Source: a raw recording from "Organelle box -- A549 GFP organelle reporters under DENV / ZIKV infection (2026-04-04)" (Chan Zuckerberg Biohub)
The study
Live A549 human lung adenocarcinoma cells, each well carrying one of seven GFP-tagged organelle markers, were imaged in 3D every 6 h on a spinning-disk confocal, either uninfected or infected with Dengue or Zika virus. Filming began a few hours after virus was added to the infected wells; no dose is given.

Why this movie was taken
It is one field of the uninfected control well (A1) of the LAMP1 set, a reference for the Dengue (A2) and Zika (A3) wells. Two grey panels show the same field. Left: GFP-tagged LAMP1, a lysosome marker, as a maximum projection that may not span the full cell depth, reduced in size, gamma 0.7; the brightest parts can saturate. Right: label-free phase, one plane. Scale 0.352 µm per pixel. Only 5 frames, at 0, 6, 12, 18 and 24 h after the first, so cells can move, divide or detach unseen between frames. Contrast is fixed; bleaching, drift and focus are not corrected. No nuclear, membrane or infection channel is shown. Fields of one well may overlap and are not independent replicates. The field was not chosen for what it shows.

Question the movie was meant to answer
Without virus, what do the cells and their LAMP1 signal look like over 24 h, and does anything change?

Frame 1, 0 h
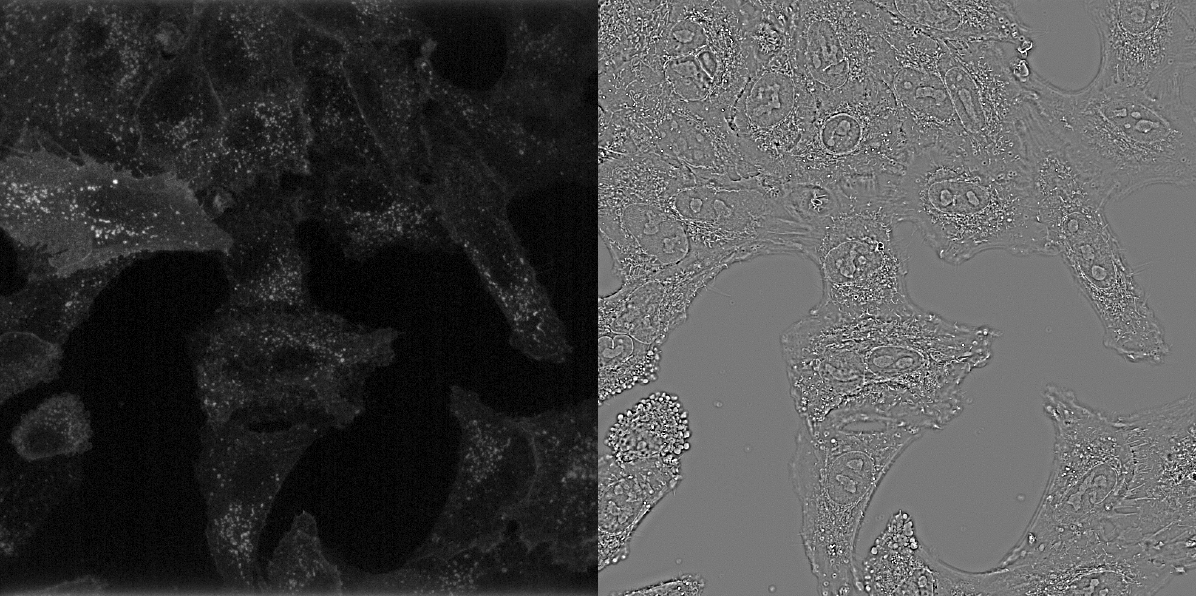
A549 cells, an epithelial-like line from a lung adenocarcinoma, are growing here as an incomplete sheet, and GFP-tagged LAMP1 marks their degradative compartments. LAMP1 is a heavily glycosylated protein of the late endosome and lysosome membrane. It is made in the ER, passes through the Golgi and reaches lysosomes either directly or by way of the plasma membrane and endocytosis. Lysosomes digest endocytosed and autophagic cargo, and motors move them along microtubules between the nucleus and the cell edge. Flaviviruses enter through acidifying endosomes, so this uninfected well shows what lysosomes and cells do over a day without virus.

At the start most cells are well spread, with clear nuclei and prominent nucleoli, and they border open substrate into which they could spread or divide. LAMP1 sits in many small, separate puncta, mostly around the dark nuclei and sparser toward the margins, as expected for a resting lysosome pool. Expression varies: one cell far outshines its neighbours, with large bright puncta plus a haze reaching its spiky edges. That haze probably reflects LAMP1 on the plasma membrane, perhaps because high expression exceeds sorting capacity. A few compact cells packed with coarse granules at the sheet's free edges may be stressed or simply poorly spread; one frame cannot tell.

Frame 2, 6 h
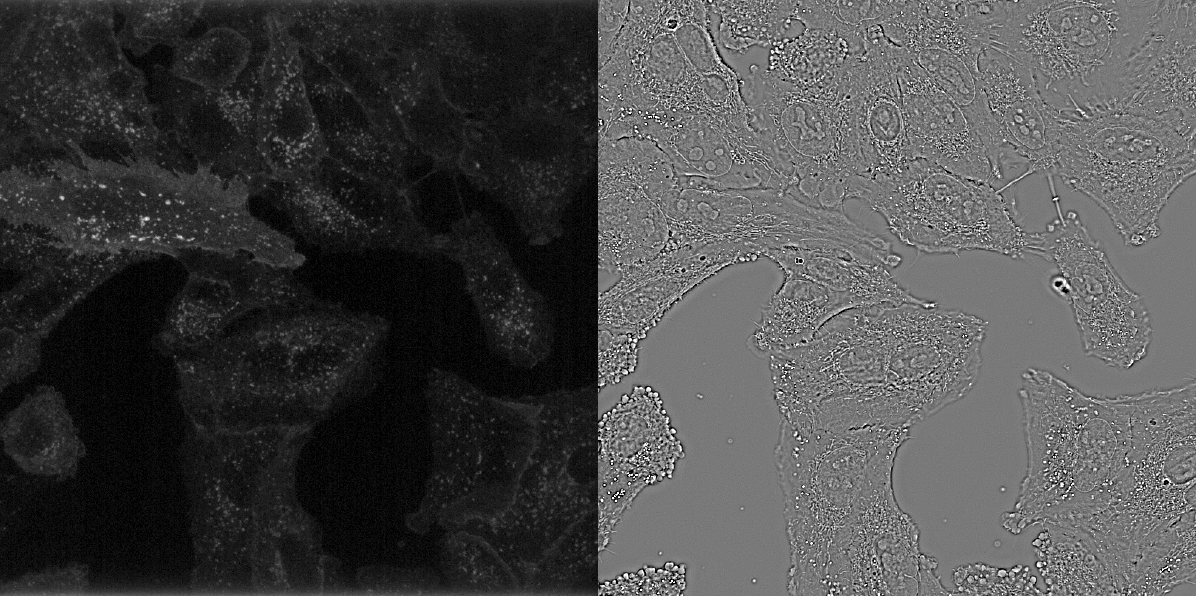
The uninfected sheet is rearranging by cell migration while its lysosome pool stays much the same. The high-LAMP1 cell has pushed its narrow tip roughly 25–30 µm forward, about 4–5 µm/h on average, across the neck that linked the upper sheet to the column of cells below. Phase shows long streaks along this protrusion, probably actin bundles pulling on adhesions. Its diffuse LAMP1 still follows the spiky margin, fitting the plasma-membrane reading. Its bright puncta are less clustered and extend farther forward, some lined up along one edge, perhaps on microtubules, though fusion or motion blur could also stretch them.

On the opposite side, an elongated cell has shortened from about 80 to 60 µm and pulled away from the sheet, leaving thin, straight strands to its neighbours, probably retraction fibres. A slit has also opened within the upper sheet, beside a compact, granular cell, so cells there are losing contact as well. Cells in the lower column have spread. Elsewhere LAMP1 remains in small, separate puncta. The isolated coarse-granular cell is still attached, so whatever its condition, it has not been lost within 6 h.

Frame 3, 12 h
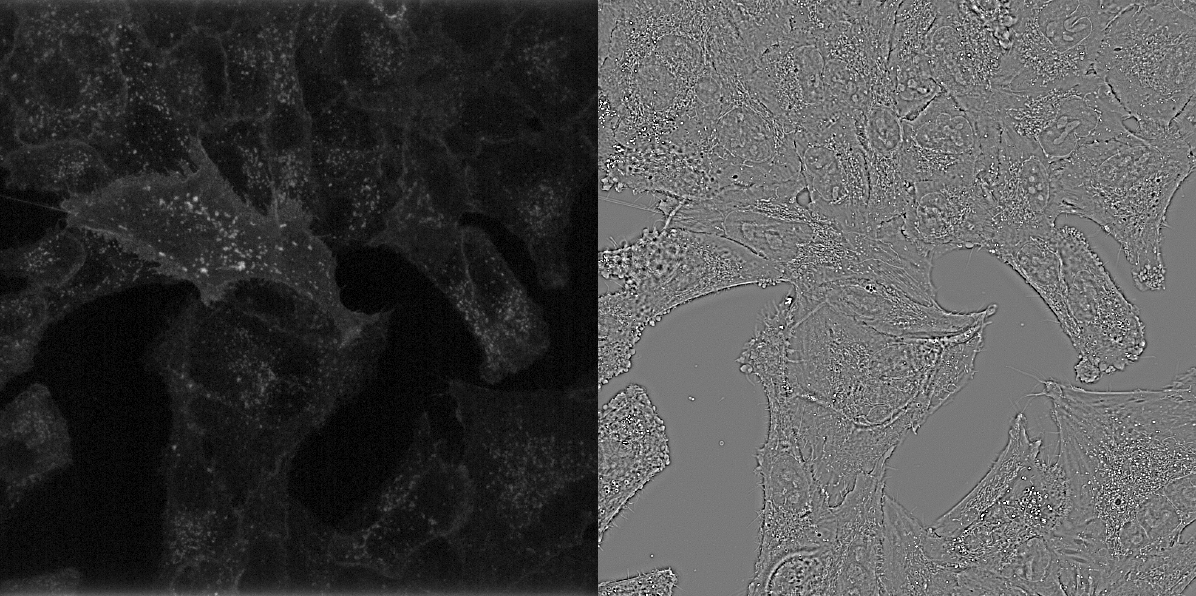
The high-LAMP1 cell is now moving as a whole. Its front has advanced about 30–35 µm onto the lower column, as fast as or faster than before, and its rear, previously outside the field, has pulled in. A thin LAMP1-positive strand trails from that rear, probably a retraction fibre still stuck to the substrate, and such a strand strengthens the plasma-membrane reading of the haze. Its large puncta have gathered in the middle of the cell, mostly ahead of what looks like its nucleus, so their earlier spread was reversible.

The elongated cell that had withdrawn is flanked again by a neighbour that extended from the sheet, and the slit within the upper sheet has closed. At the lower right, a granular cell has spread into a long wedge. The isolated coarse-granular cell remains attached with a smoother edge and finer granules, which argues against it dying, though focus may contribute. Elsewhere LAMP1 stays in small puncta: cell shape and position change much more than the lysosomes do.

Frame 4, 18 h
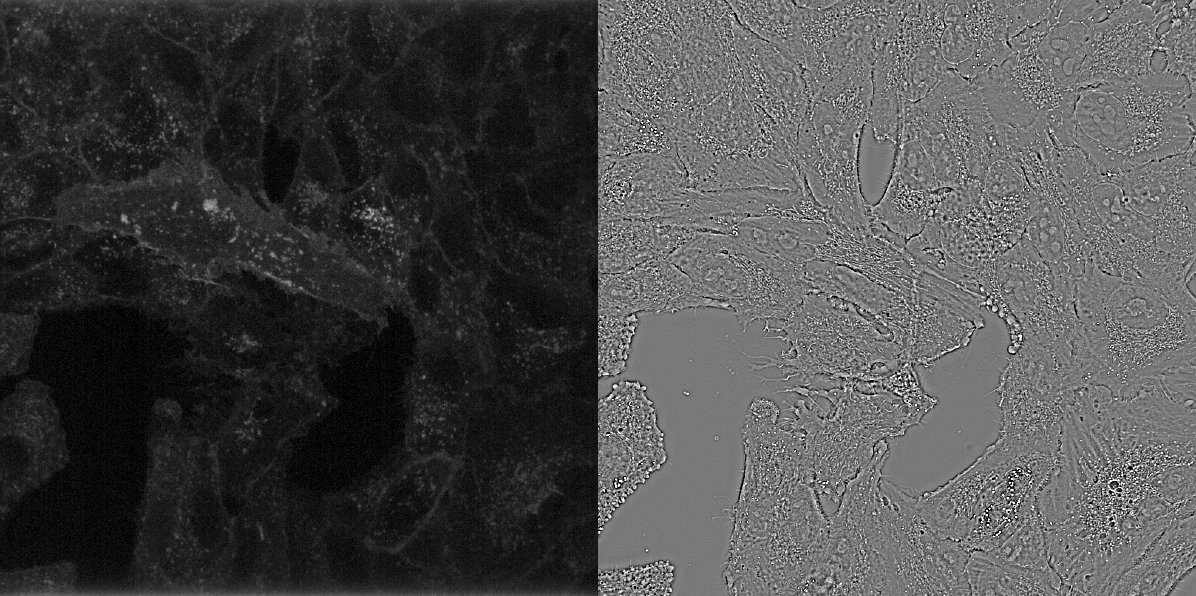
The uninfected sheet is closing its gaps. Cells now cover the right-hand side, leaving only a pocket beside the lower column, and the elongated cell there can no longer be told apart from its neighbours. Closure is not one-way: a narrow slit has opened within the upper sheet, and the column has partly drawn apart, its ragged edge bearing thin, probable retraction fibres.

The high-LAMP1 cell has stopped advancing. Its tip lies almost where it was, while the cell has become a straight-sided band lined with phase streaks, probably actin under tension. Many of its puncta have gathered into a clump about 4–5 µm across, either crowded lysosomes or one enlarged compartment.

In the column, scattered puncta have given way to two compact clusters. Division is possible, but rearranged neighbours would look similar. Near the bright cell's tip, another cell holds dense, bright puncta matching coarse phase granules; it may have moved in or accumulated lysosomes.

The isolated granular cell remains attached but has a beaded edge again, so its smoothing at 12 h was no lasting recovery.

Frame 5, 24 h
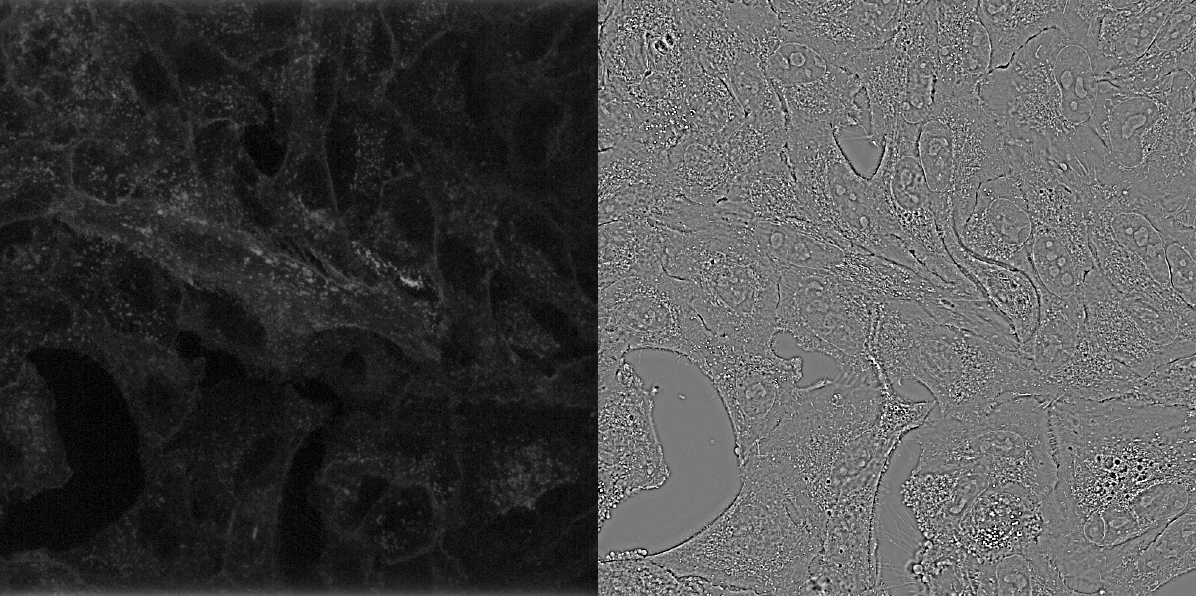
The uninfected sheet is close to continuous after another round of spreading, with only about 4% of the field still bare. Cells of the lower column have flattened outward, replacing the ragged, drawn-apart edge with a smooth arc around the left pocket. The right pocket is reduced to a crescent and small holes, and the upper slit has shrunk. The isolated granular cell has stayed attached for the full 24 h.

The high-LAMP1 cell, if this band is the same cell, has advanced another 20–25 µm, so its halt at 18 h was a pause. Its large clump is gone and smaller puncta line its upper side, which favours crowded lysosomes that dispersed over a single enlarged compartment, though fission is possible. Its brightest puncta are dimmer while its haze has hardly changed, as expected if the clump broke up, though focus could contribute. The neighbour with dense puncta now looks squeezed into a narrow cell, its LAMP1 strung along it.

At the lower right, the granular wedge-shaped cell has apparently drawn in to a LAMP1-rimmed body about 25 µm across, pressed against a neighbour's nucleus. It may be rounding up or lying over or under that neighbour; engulfment cannot be excluded. No division is identifiable. Over the day lysosomes reposition, and LAMP1 puncta become sparser and dimmer while the diffuse signal of most cells stays nearly level, a changing baseline for the virus wells.

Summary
A549 cells migrate and spread as a loosely connected sheet, while LAMP1 marks the late endosomes and lysosomes that digest their cargo. At 0 h most cells held many small LAMP1 puncta, mostly around the nuclei, and about 30% of the field was bare. By 6 h one high-LAMP1 cell had extended over the neck joining the sheet to the column below, an elongated cell had withdrawn, leaving strands, and a slit had opened in the upper sheet. At 12 h that slit had closed and the bright cell's rear had followed, trailing a probable retraction fibre. At 18 h its tip had nearly stopped and many of its puncta had gathered into a clump; the right side had filled in, but another slit opened and the column partly drew apart. By 24 h only about 4% of the field was bare, the clump was gone, and the bright band reached about 80–90 µm from its starting point if it is the same cell. Motors moving along microtubules probably reposition the lysosomes, but neither is labelled.

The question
The movie answers partly. Without virus, the followed cells stay attached and active, and bare area falls steadily, about 31, 25, 18, 11 and 4% from 0 to 24 h. No division can be identified, so spreading and migration are the closure seen here; unseen divisions remain possible. LAMP1 stays mainly in small puncta, but outside the bright cell the detected puncta become about a third sparser per cell area and the brighter ones about a third fainter over the day, while diffuse LAMP1 changes little. Two other fields of this well showed smaller declines in punctum density and one none, so uniform bleaching alone does not explain it; cell thinning, focus or a real shift of LAMP1 could. The bright cell's haze fell mainly in the first 12 h. Clustering (18 h) and a dense-puncta neighbour (18 and 24 h) occur without virus, and other fields of the well also hold cells with dense, bright puncta. Clustering, dimming or crowding in virus wells therefore needs comparison with several control fields and wells.

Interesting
1. The high-LAMP1 cell's lysosomes clumped as its advance paused at 18 h and were dispersed when it had advanced again. Lysosome position may be linked to migration, but its puncta were also gathered centrally at 12 h while it was advancing, and in other work forcing lysosomes to the periphery reduced protrusion (PMC13703789). Confidence is low, with one cell and one pause. Test: image every few minutes with a microtubule label, then perturb Arl8 or kinesin-1.

2. A lower-right cell gains large, coarse phase vesicles, about 2 µm across: one or two at 12–18 h and roughly nine at 24 h, lying within a hazy LAMP1 patch. A549 cells can form multilamellar bodies, shown after 11–25 days of culture (PMC5085087), so lamellar-body-like organelles are possible, but lipid droplets or swollen endosomes fit too. LAMP1 is no brighter at the vesicles than just around them. The vesicles are clear; their identity is a guess. Test: lipid and acidity dyes, ABCA3 staining, electron microscopy.

3. LAMP1 outlines the bright cell's spikes and, more faintly, other cell borders. Newly made LAMP1 reaches lysosomes largely through the plasma membrane (PMC13193097), so surface LAMP1, from high expression or lysosome exocytosis, is plausible; I am moderately confident for the bright cell. Test: antibody to LAMP1's luminal domain on unpermeabilised cells, across expression levels.

